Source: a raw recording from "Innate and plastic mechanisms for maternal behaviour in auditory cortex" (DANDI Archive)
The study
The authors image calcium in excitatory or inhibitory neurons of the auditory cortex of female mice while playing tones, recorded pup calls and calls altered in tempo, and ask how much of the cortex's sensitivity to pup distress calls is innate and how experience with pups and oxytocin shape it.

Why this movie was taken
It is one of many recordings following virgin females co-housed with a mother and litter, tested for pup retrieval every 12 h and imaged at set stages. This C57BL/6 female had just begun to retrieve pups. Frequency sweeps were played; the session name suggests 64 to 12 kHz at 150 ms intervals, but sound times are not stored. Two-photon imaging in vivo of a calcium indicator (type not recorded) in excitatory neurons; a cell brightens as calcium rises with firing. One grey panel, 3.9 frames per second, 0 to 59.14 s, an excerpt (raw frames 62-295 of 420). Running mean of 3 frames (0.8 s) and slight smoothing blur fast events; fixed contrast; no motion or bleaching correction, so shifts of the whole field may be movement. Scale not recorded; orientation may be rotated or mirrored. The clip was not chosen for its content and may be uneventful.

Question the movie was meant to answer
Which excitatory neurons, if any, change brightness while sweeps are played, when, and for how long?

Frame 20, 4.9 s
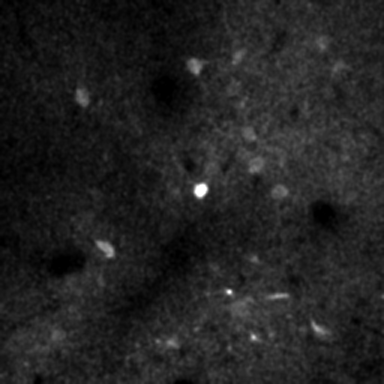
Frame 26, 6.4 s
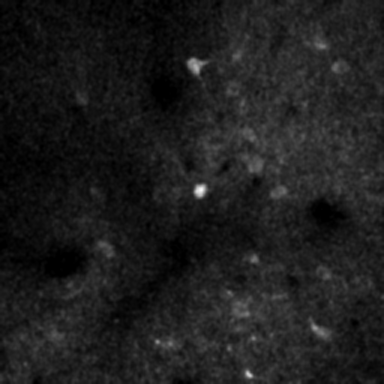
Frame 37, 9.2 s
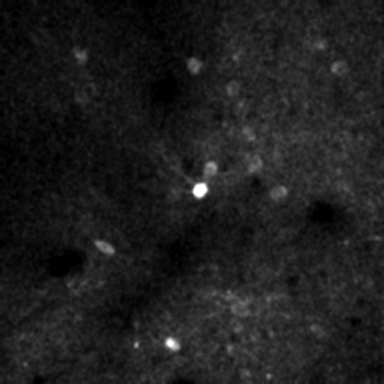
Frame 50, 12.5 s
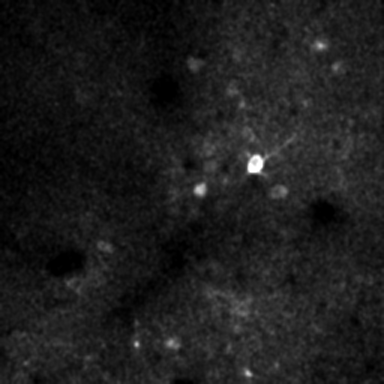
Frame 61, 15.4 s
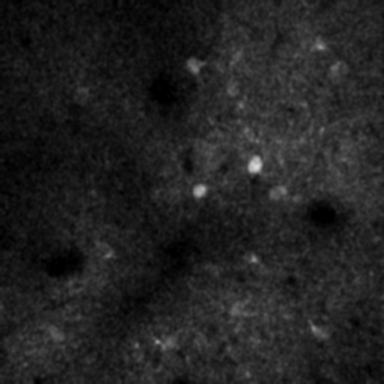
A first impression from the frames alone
Clock-like neuropil wave about every 10.3 s recruits the same weak structures while strongly bursting cells run on other timings. Seen: neuropil peaks near 5.1, 15.4, 25.9, 36.1, 46.5 and 56.8 s, each with the same few structures. Inference: such a narrow spacing suits an external schedule (about 40 imaging frames) better than spontaneous cortical events, so this weak set may be sound-locked, directly or through sound-triggered movement or arousal. A slow intrinsic or vascular rhythm near 0.1 Hz remains possible.

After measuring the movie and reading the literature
Cortex brightens on a 40-frame clock
In one mouse's auditory cortex a dim field-wide glow and four of 45 measured spots brighten every 40 imaging frames (10.2 s), probably each time the sound was played, while the other 41 show no such rise; the sound times themselves were not recorded.

First, what could not be tested: sound times are not stored and no silent recording was offered, so the cause of this rhythm is inferred.

What is seen is clear. In one movie the background of this patch of auditory cortex brightens for about two seconds at 6 of 6 points spaced 39.9-40.5 frames apart, each rise reaching half height within two frames of a multiple of 40 raw frames. Four of 45 measured spots lock upward with it, each positive in 6 of 6 events: a small upper soma, a spot below centre, a curved lower-right process and a lower-left structure. Picks from the first three events were 93% positive in the last three, although one unrelated phase also held out well.

The other 41 spots show no significant rise on the schedule. Two groups, with no overlap among their top six, fire at 21.0 and 33.5 s and lift the neuropil too. Five spots fall on the schedule, about three more than chance; similar falls at other phases mean I cannot call this suppression. My spots came from a maximum projection and favour strong bursters.

An external clock is the best reading, at about 90%. A second mouse, EV42, shows the same absolute phase in 5 of 6 events (p=0.003). This mouse one stage earlier matches the phase in 6 of 6 but shows no 40-frame period. A third mouse hearing tones has a 20-frame period but misses the phase I predicted. Two further movies fail the phase test. So 1 of 5 other movies passes both tests and 3 of 5 at least one; the joint phase result of 0.006 becomes 0.064 without EV42. File lengths fit one sound per 40 frames (arithmetic mine). Averaging three frames could not create the period.

That the response is mostly auditory is less sure, about 70%. Tones can evoke whisking that modulates this cortex (PMC13326863). Image movement is greatest around the presumed onset, though not distinctive just after it, and one vessel appears to widen in 5 of 6 events while another narrows in 6 of 6. Template similarity stays flat, but axial shift, vessel change and arousal remain open.

The locked set weakens over the six events, but neuropil declines over five of them as well, so I claim no selective adaptation.

Sound-evoked groups distinct from ongoing groups are already described in awake auditory cortex with far more cells (PMC9534770). The source paper could not be opened. What remains is a likely, still unverified, way to recover sound times in some of these files.

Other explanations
1. Slow intrinsic or vascular 0.1 Hz rhythm, about 5%. For: period near 0.1 Hz. Against: SD 0.24 frame over five intervals, short peaks on a flat baseline, shared absolute phase in EV42.

2. Sound-triggered movement, whisking or arousal as main driver, about 20%. For: tones can evoke whisking and whisking modulates a subset of auditory-cortex cells (PMC13326863); in-plane movement is largest in the window from two frames before to two after the presumed onset. Against: movement in the four frames from onset ranks only 16 of 40 phases, and template correlation is flat, 0.868-0.880. Body movement was not recorded, so untested.

3. Axial shift or vessel change, about 8%. For: one vessel (v3) looks larger in 5 of 6 events (mean +56 pixels against -36, SD 37, at other phases) and v1 smaller in 6 of 6 (-94 against -13, SD 81); v2 shows nothing (similar). Against: opposite signs at two vessels, stable-spot contrast changes of mixed sign in both spots measured, flat template correlation. Axial motion cannot be corrected in one plane.

4. Light leak or detector gain, about 2%. Against: the rise varies among tiles, 12-36% in the upper half and 6-18% in the lower, and 41 of 45 ROIs lack a local rise.

5. The other cells are also sound-modulated, about 15%. For: 5 of 45 ROIs fall at the sound at p<0.05 where about 2 are expected. Against: similar numbers fall at other phases.

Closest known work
Nearest opened: PMC9534770 (Filipchuk et al. 2022; passages). Same: two-photon imaging of mouse auditory cortex, sound-evoked groups of cells that differ from ongoing groups when awake. Differs: up to 1,200 neurons at 30 Hz, known sound times, neuropil subtracted, no maternal co-housing. Left as new: only this animal and stage, and the recovery of a likely sound clock from frame numbers, which is a dataset detail rather than biology.
PMC13326863 (Zimmer-Harwood et al. 2026; passages): sound-triggered and spontaneous whisking in auditory-cortex excitatory cells; bears on the movement rival.
PMC7677212 (source; could not be opened): same recordings; contents unread.
PMC8387235 (passages): co-housed virgins, auditory-cortex photometry and units to pup calls; not this sweep imaging.
PMC7804939 (abstract only): two-photon sweep responses, about direction selectivity.
PMC5614559 (opened, no neuropil passage): tuned thalamic axons, a possible neuropil source.

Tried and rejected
Sound suppressing bursting cells: not established. 5 of 45 ROIs fall at p<0.05, uncorrected, but 9 fall at phase 0 and 7 at phases 20 and 28 in a five-event scan, and a rising surround makes ROIs look as if they fall; onset deficit p=0.12. Not excluded either. Lateral motion: no clear locking, but largest around the presumed onset. Bleaching cannot make the period, but could add to the decline. Display saturation: 0.025% of pixels clipped. Off-schedule groups: the top six ROIs at 21.0 and 33.5 s do not overlap; (269,312) in the latter was also one of five held-out picks. Claim that three other movies fully repeat the clock: withdrawn after a check.

